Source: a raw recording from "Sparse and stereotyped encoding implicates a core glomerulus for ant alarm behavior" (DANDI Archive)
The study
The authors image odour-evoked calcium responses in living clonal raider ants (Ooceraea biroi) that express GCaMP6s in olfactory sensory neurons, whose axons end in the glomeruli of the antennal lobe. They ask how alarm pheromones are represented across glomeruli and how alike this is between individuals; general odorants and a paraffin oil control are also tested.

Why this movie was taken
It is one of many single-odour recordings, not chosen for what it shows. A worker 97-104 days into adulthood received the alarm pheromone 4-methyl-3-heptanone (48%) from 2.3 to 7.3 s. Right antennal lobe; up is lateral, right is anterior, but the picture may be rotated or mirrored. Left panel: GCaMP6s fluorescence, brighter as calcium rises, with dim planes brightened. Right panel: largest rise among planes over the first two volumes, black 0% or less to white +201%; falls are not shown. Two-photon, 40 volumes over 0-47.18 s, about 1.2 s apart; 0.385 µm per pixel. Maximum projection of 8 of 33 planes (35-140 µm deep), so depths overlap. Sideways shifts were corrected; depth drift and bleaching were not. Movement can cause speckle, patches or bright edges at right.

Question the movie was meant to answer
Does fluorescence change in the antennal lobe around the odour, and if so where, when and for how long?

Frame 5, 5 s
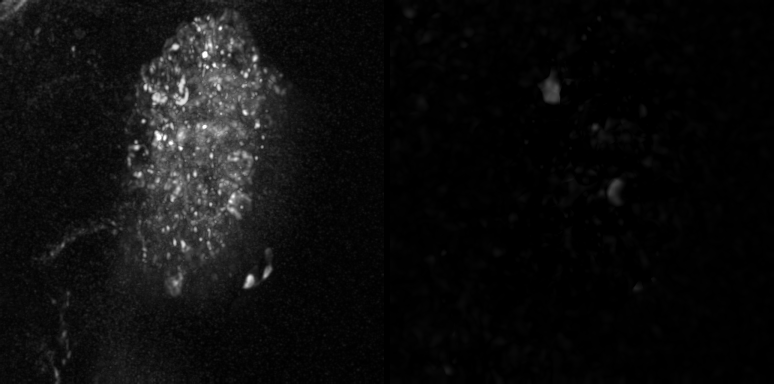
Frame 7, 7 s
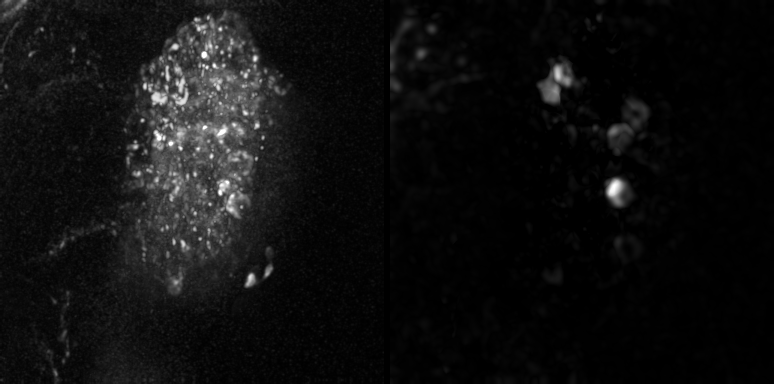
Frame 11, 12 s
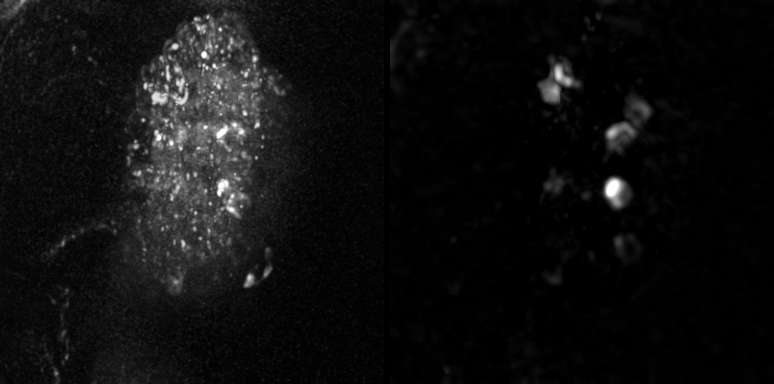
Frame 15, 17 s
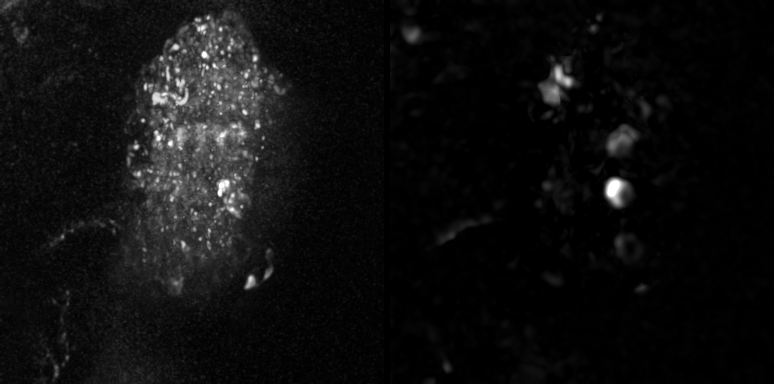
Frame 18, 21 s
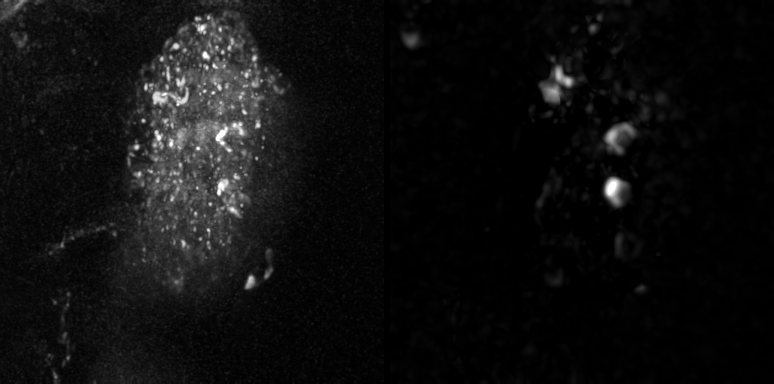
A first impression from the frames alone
Response size and persistence separate: the weaker, early glomerulus outlasts the strongest one. Frames: both sites start to rise at about 5 s. The strongest glomerulus reaches the top of the map's range, loses its saturated core by about 24 s and is close to baseline by 45 s. The first patch never saturates, dims only slowly and keeps its outline to 47 s, about 40 s after the odour command. Known: GCaMP6s alone should decay much faster than this. Inference: lingering odour shared by the whole antenna cannot by itself give such different recoveries, so receptor affinity or unbinding, adaptation, or calcium extrusion probably differs between the two axon populations. A lasting channel beside a decaying one could let the ant read time since alarm. The notes say the pair recurs in a second trial. Depth drift could speed the apparent decay of the strongest glomerulus.

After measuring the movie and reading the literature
Early ant pheromone glomerulus outlasts its brighter partner
In one ant given an alarm pheromone for five seconds, the smell-processing cluster that switched on first stayed lit for about 40 seconds while a brighter one faded, in two of two trials, but part of that fading arises because the tissue shifts in depth.

The needed depth-tracked test cannot be run here: the movie keeps the maximum of 8 planes 15 um apart, and a glomerulus that slips between planes looks as if it were recovering. That limits everything below.

The observation stands. The patch beside the hook reaches half-rise at 4.9 s, the strongest glomerulus at 6.2 s. The patch ends at 64% of its peak, the strong site at 20%. Pixels that never hit the display ceiling agree. The repeat trial in this ant gives the same order, so 2 of 2.

Part of the contrast is drift. Silent landmarks around the strong site fall to 0.69 (0.53 in the repeat), those around the early patch to 0.82 (0.78). A cup and a ring beside the strong site fade with it, and its outline changes. Crude corrections leave it at 0.26-0.5 against 0.7-0.8 for the patch. The size of the true gap is unknown.

A fairer pair is the early patch and the patch touching it. Their landmarks fade equally, yet the second starts about a second later and ends at 0.43 against 0.66; in the repeat, 0.42 against 0.66. So recovery differs between neighbours in 2 of 2 trials, although they may lie at different depths. The early patch is not a movement effect in this ant: none of 1,237 silent windows in its three trials reached such a late level, and it stays dark with 4-methyl-3-heptanol.

The claim that the weaker site outlasts the stronger is narrower. The touching patch is brighter in peak pixels in only one of two trials. Against the strongest glomerulus, the early patch is weaker in one movie of four and stronger in one; two are clipped. Two other ants show the same persistence order, but by position only and with heavy drift.

The cause is untested. The first reader held that lingering odour alone cannot give different recoveries. It can if receptors differ in sensitivity: the more sensitive one turns on sooner and off later. At four sites, picked after viewing, persistence falls as onset gets later in both trials, with the last two tied in the repeat. Slow unbinding or calcium removal would not explain the early start. No dose series, odour record or spikes are available, and nothing tests whether the ant reads time since alarm.

The source paper was not readable. The nearest paper opened, PMC11265976, plots such traces but, in the text read, does not compare decays between glomeruli. In flies one odour can hold one receptor active for minutes and not others. This is a probable new case of a known kind.

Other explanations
1. Depth drift alone makes S fade. For: landmarks by S fade over the same seconds and its outline is lost. Against: P_up differs from P at equal landmark loss. Whole effect about 20%; a partial share of the P-S gap is near certain.
2. Drift makes P's plateau. For: P ends at or above its peak in the 2 other ants. Against, main ant: odour-timed onset, stable outline, 0 of 1,237 silent windows as high, absent with heptanol. About 5% in this ant; open in the others.
3. P-specific slow unbinding, adaptation, presynaptic inhibition or calcium extrusion: untested; does not by itself explain the early onset. About 35-45% of the real part.
4. Display ceiling: rejected by never-clipped pixels. 5. Projection: the right panel takes the maximum of 8 planes 15 um apart, so a site can leave its plane or be replaced by another one; P and P_up may lie at different depths, which equal box landmarks do not fully exclude. 6. Baseline from only 2 volumes scales traces but not normalised decay; bleaching or focus loss affects P's surroundings by about 18-22%.

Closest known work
PMC11265976 (opened, nearest): same lab, species, indicator, neurons and odour; plots per-glomerulus time courses and reports one age-dependent slower decline; does not, in the text read, compare persistence between glomeruli for one pheromone. PMC4735300 (opened, passages): in flies, methyl propionate drives Or42b for about 220 s after 0.5 s, but not Or59b or Or22a; the same principle of receptor-dependent offset to one odour, in spikes, with longer duration. PMC5960692 (opened, passages): post-odour calcium in fly sensory axons is odour-specific but did not predict past odour identity. PMC11449909 and PMC4994068 (abstracts only): offset coding in moth and fly sensory neurons; presynaptic GABA reshaping sustained responses. Left as new: the early-on, long-lasting order among glomeruli for this ant pheromone, in 2 trials of one ant.

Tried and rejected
Display ceiling as cause. P as pure drift in this ant. Reading S's full decay as biology. 'Weaker outlasts stronger' as a general rule: P_up is brighter than P in only 1 of 2 trials, and P is brighter than S in one other ant. Other two ants as clean replicates. 3-hexanone as a control for the pair. An earlier draft called P_up simply the brighter patch; corrected.

